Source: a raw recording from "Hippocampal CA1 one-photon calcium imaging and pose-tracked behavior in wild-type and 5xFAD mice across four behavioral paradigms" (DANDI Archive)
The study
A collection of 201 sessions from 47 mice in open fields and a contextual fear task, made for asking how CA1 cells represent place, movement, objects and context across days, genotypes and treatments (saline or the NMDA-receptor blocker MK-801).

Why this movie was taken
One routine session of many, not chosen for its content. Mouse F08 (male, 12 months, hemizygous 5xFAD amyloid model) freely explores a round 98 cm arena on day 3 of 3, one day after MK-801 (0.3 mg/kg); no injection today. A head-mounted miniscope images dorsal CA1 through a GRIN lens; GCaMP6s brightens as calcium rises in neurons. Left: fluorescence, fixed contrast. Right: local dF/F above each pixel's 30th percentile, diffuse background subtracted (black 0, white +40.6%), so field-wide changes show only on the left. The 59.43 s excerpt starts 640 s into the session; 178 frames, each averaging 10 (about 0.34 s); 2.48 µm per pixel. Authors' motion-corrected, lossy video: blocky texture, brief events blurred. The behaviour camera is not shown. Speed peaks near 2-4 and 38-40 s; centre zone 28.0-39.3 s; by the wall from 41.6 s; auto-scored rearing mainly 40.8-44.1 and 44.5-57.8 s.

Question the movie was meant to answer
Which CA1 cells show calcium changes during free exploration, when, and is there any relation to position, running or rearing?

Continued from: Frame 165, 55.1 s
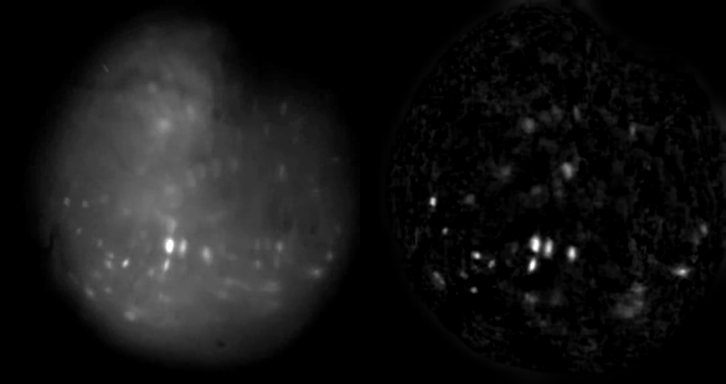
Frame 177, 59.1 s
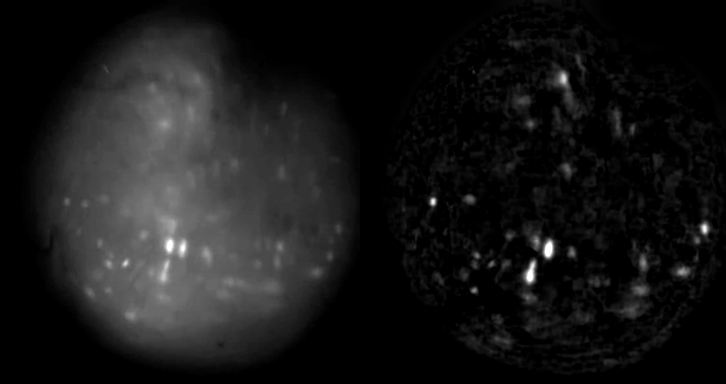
The compact lower-middle set breaks up while auto-scored rearing continues and the mouse barely moves. The brightest neuron loses calcium from about 55.5 s and is down to about half by 57.8 s. The lower part of the signal to its right climbs to the display ceiling by 56.4 s and stays there, probably through renewed bursting. At 46 s it was the upper part that rose, so this is probably a different, overlapping neuron. The cell farther right also fades. The neuron left of the group returns, peaking near 56.4-56.8 s, with a small cell below it at 55.7 s. A right-edge cell rises from 56.4 s and remains raised. The small cell beneath dims slightly by 57.1 s; from 57.8 s a second signal appears about 25 µm below it and brightens to 59.1 s, probably a close neighbour.

After rearing ends at 57.8 s, a signal near the upper border appears with a streak by 58.4 s, followed by a weak upper-right streak and a lower-right signal. The tissue does not shift sideways by more than about 2.5 µm, so changed input or a small focus change is likelier than lateral movement.

Across this minute, neither running, centre occupancy nor rearing alone accounts for the turnover. Place coding remains plausible, but needs the path and repeated visits.

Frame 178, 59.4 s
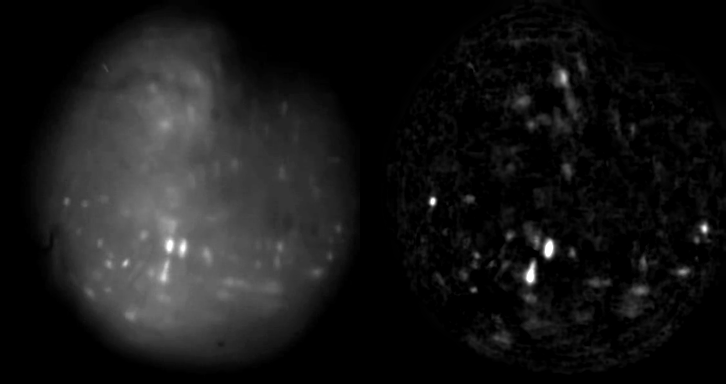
CA1 activity barely changes in this last third of a second. The lower part of the signal right of the brightest neuron, the newer of the small signals beneath and the right-edge cell all keep their calcium high, and the left-edge cell rises a little further. GCaMP6s clears slowly enough to bridge so short a gap, so this does not show whether they are still firing. The brightest neuron and the older small cell beneath it continue to fade, and a lower-right cell dims slightly.

The clearest loss is in the upper-right streak, which was faint already and drops by about half in one frame. That is quick for GCaMP6s clearance in a soma; a thin dendrite might clear faster, or a small focus change could dim it, while sideways movement is too small to explain it. The upper-border signal and its own streak persist with only slight loss, so a real transient there, perhaps a soma with its dendrite, gains some support.

The excerpt ends with several cells still raised after rearing has stopped, so slow indicator decay alone could blur any link to when rearing ended.

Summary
Dorsal CA1 pyramidal neurons fire in bursts when their combined inputs are strong enough, and GCaMP6s reports each burst as a slow calcium rise and decay. Throughout the minute a small, changing set of cells was active. A lower-middle group was raised at 0 s; its neurons then followed separate courses, several switching on at 4.7-6.4 s as the mouse stopped by the wall. An upper-central neuron fired at 13-19 s, again at 28-30 s and again at 40-41 s. Scattered left and lower-right cells were active at 15-25 s. One lower neuron climbed from 25.2 s, before centre entry, and others joined in stages at 28-31 s. A few held their calcium to 34.6 s while the mouse sat nearly still, and others took over at 35-37 s. Most dimmed from 37-38 s, around the run and centre exit. At the wall, activity ebbed, then different lower cells rose at 43-47 s. A compact lower-middle set lasted until about 55 s, then broke up.

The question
Partly answered. The movie clearly shows which cells change and when: compare 0.0, 14.8, 27.5, 40.6 and 59.4 s. For running, the diffuse glow followed speed (rank correlation 0.75 over 2-s means), about 14% brighter at 9 cm/s or more than at 3 cm/s or less in upper tissue, but unchanged in the lowest tissue. Compact bright cells did the reverse, covering most area while the mouse was slow. For position, no cell is proven, but the upper-central neuron was active only away from the wall or just after crossing zones, and the brightest neuron surged only by the wall (about 5 and 46 s) and was silent in the centre. Other cells fired in both. For rearing, several cells rose around the first rear (5.4-7.0 s), yet cells turned over within one long bout (44.5-57.8 s), so rearing as a state does not explain them. Place coding fits but is untested without the path. One mouse cannot reveal genotype or MK-801 effects.

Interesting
1. Diffuse glow and compact cells moved in opposite directions with speed. The glow could sum dendritic and out-of-focus calcium driven during running, while blood volume or focus could mimic it. Glow also rose with speed in three other mice from this dataset (0.46-0.86; two wild-type, one 5xFAD), but the inverse relation of compact cells did not recur. The glow link is fairly certain, its cause is not. Test: add a calcium-insensitive channel and align full-rate traces to speed.

2. Streaks beside one soma faded first. After 21.5 s the streak fell to about a tenth of its peak in 1.3 s while the soma kept about two thirds, and a similar streak began to fade first in the same neuron at 36.3-37.3 s. Thin dendrites may clear calcium faster. Confidence is moderate: the tissue did not shift sideways, but focus is untested. Test: two-photon imaging of sparsely labelled cells with a calcium-insensitive marker.

3. Cells held calcium for many seconds, and others turned over, while the mouse barely moved (30-36 and 46-57 s). This could reflect lingering in a place field, since CA1 place cells can encode location during immobility [PMC13400744], or heading, or impaired calcium clearance in this amyloid-model mouse. Neighbours differed too: the signal right of the brightest neuron is probably two overlapping cells with separate courses, in line with work finding that neighbouring place cells share no more spatial tuning than distant ones [PMC12933062]. The plateaus are clear, the cause is a guess. Test: full-rate, demixed traces aligned to path and heading, compared with wild-type and saline mice.

